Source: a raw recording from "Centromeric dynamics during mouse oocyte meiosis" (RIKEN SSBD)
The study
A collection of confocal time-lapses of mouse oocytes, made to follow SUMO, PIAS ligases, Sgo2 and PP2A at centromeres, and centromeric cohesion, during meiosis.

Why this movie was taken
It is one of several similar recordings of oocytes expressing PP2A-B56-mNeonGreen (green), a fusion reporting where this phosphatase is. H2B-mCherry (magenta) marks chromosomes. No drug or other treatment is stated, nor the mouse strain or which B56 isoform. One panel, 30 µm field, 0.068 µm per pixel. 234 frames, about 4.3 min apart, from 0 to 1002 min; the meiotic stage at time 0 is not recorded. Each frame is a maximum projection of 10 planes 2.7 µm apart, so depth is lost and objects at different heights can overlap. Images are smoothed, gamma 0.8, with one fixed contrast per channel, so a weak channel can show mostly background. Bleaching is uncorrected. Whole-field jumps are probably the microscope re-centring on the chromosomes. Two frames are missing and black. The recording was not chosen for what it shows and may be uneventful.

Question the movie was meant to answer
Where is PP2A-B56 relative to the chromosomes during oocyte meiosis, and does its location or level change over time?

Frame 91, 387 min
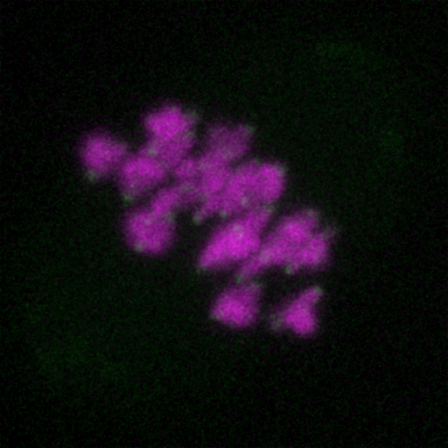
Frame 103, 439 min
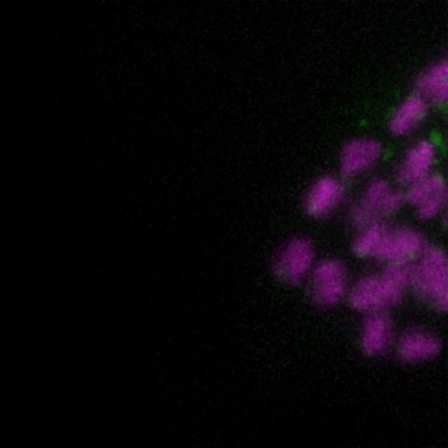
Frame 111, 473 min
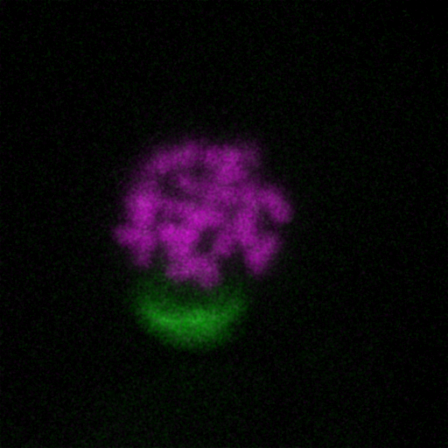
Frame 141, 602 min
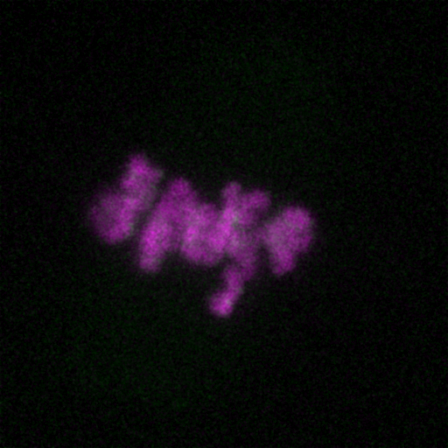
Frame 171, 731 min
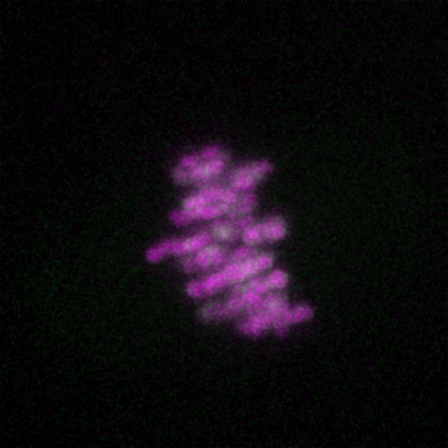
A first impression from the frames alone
PP2A-B56 builds a structured, bright-rimmed midbody: cup, then ring with a central spot, then elongated body with brighter ends. Seen: after homologues separate, PP2A-B56-mNeonGreen forms a 7–8 µm cup at 473 min, becomes much brighter by 486 min, shows a rim and a separate central spot at 512 min, and is an elongated body with bright ends and internal streaks at 542 min. It is by far the brightest PP2A-B56 structure in the movie and lasts at least an hour. Known: PP2A-B56 bound to KIF4A acts at the central spindle in other cells. Inference: the phosphatase may be stored in, or act on, a layered meiotic midbody during polar body extrusion, and the cup may be one face of a ball-and-socket midbody. Its arrangement into rim and core is not explained by the cohesin-protection role that motivated the movie. Overexpressed tag could exaggerate it.

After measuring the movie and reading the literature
Tagged phosphatase forms a cup between egg chromosomes
In three of three mouse eggs that could be followed, a tagged phosphatase (PP2A-B56) gathered as dots between the separating chromosomes, merged into a bright cup and shrank to a slab, probably the bridge to the first polar body, where related proteins are already known; its apparent rim and core may be only a viewing effect.

No movie here carries tubulin, a membrane or midbody marker, free mNeonGreen, a binding mutant or separate planes. What the green body is, what recruits it and what it does are therefore inferences. What it looks like can be counted.

In three of three oocytes that could be followed, PP2A-B56 behaves the same way. Almost nothing green lies off the chromosomes before anaphase I. As homologues separate, dots appear between the sets (6 to 48 in main frames 103-107), merge into a curved sheet, and shrink to a slab. A fourth movie lost its oocyte. The first reader's start, frame 111, misses this beginning.

The body is bright, about six- to sevenfold the metaphase I chromosomes, but only about twofold the late metaphase II chromosomes in the two oocytes that reach that stage under observation, with its peak clipped. 'By far the brightest' is thus too strong on the measurable values.

The rim-and-core reading does not hold up as a general claim. A ring with a separate central spot is seen in one of three oocytes, and that spot is the earlier crescent shrinking into a bar. A simulated uniform curved sheet, imaged at 2.7 µm steps and projected, gives crescents with dim domes, a rim with a central spot, and streaks, according to tilt and curvature. Projection is sufficient, though the original planes are needed to prove it.

The site is expected. In HeLa cells a B56 subunit lies at the midbody and binds phosphorylated CYK4/RACGAP1; KIF4A with PP2A-B56 regulates the anaphase central spindle. In mouse oocytes MKLP1 and RACGAP1 build a ring and a cap facing the polar body. A midzone that becomes a midbody is the best reading (0.93).

Whether B56 sits in that cap is less certain. The bright face points away from the egg set in two oocytes but toward it in the third, where the camera followed the polar body, and weak late shifts also reverse. The cup flattens after about 40 to 85 minutes, whereas the published cap is complete at 60 and gone at 140. These count against a simple match, though projection weakens the orientation test.

What is left as new is the live assembly of tagged PP2A-B56 at this site in meiosis I, in three oocytes. The source paper was not found, so it may already show it. Staining endogenous B56 with RACGAP1 and tubulin, and imaging free tag and an LxxIxE-binding mutant in separate planes, would decide.

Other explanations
1. Separate rim and core layers (first reader): for, main 117-121; against, 1 of 3 oocytes, spot continuous with crescent and clipped, projection of one sheet is sufficient. 0.15; needs z-planes.
2. True ball-and-socket cap like MKLP1/RACGAP1: for, place, curved shape and flattening; against, 2 of 3 orientation and earlier flattening. 0.35.
3. Overexpression exaggerates a genuine site: not excluded, 0.4. Free tag trapped in the bridge: against, discrete midzone spots form while the surrounding cytoplasm is dim; no free-tag control; 0.04.
4. Bleed-through from H2B, debris or autofluorescence: against, no chromosome-shaped source, onset at anaphase in 3 of 3; 0.02.
5. Phosphatase storage (first reader): nothing tests it; not supported.

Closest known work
NEAREST, PMC5586252 (opened): PP2A catalytic, scaffold and B'gamma1 (a B56) subunits at the midbody dark zone and bulge in HeLa, binding PLK1-phosphorylated CYK4/RACGAP1. Same: B56 at the midbody. Differs: mitosis, no live assembly, no cup.
PMC10654508 (opened): mouse oocyte meiotic midbody with ring plus polar-body-facing cap of MKLP1 and RACGAP1, live MKLP1-GFP from midzone at anaphase I to cap to remnant; CITK, ECT2 and CEP55 in the ring only. Same: site, course. Differs: no PP2A in the passages read; cap timing and constant orientation differ from ours.
PMC7108865 (opened): cites Bastos et al. 2014 (not opened) for KIF4A-PP2A-B56 at the anaphase central spindle, human cells.
PMC12357305 (opened): review, B56 redirected to KIF4A in anaphase.
PMC13689505 (opened): review of the ring-cap midbody; the search for PP2A returned nothing.
PMC7072534 (opened): PP2A-B56 in mouse oocytes; no passage on midzone or midbody returned.
PMC6398977 (opened): B56 isoforms; only cites Bastos.
PMC10979585 (abstract only): KIFC3 at the mouse oocyte midbody.
LEFT AS NEW: live assembly of tagged PP2A-B56 from spots to cup to slab in mouse oocyte meiosis I, three oocytes.

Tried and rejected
Rim and core as a general structure: 1 of 3, and a projected uniform sheet suffices. Constant polar-body-facing cup: 2 of 3. 'By far the brightest': only about 2-fold late MII chromosomes by mean, with clipping. My own earlier 7-24 fold ratio: biased by mask choice, replaced. Metaphase origin or background spots: nearly none before anaphase. L5 as a replicate: empty. Smooth decay of signal: contradicted by L7. Source paper: not found in open PMC.

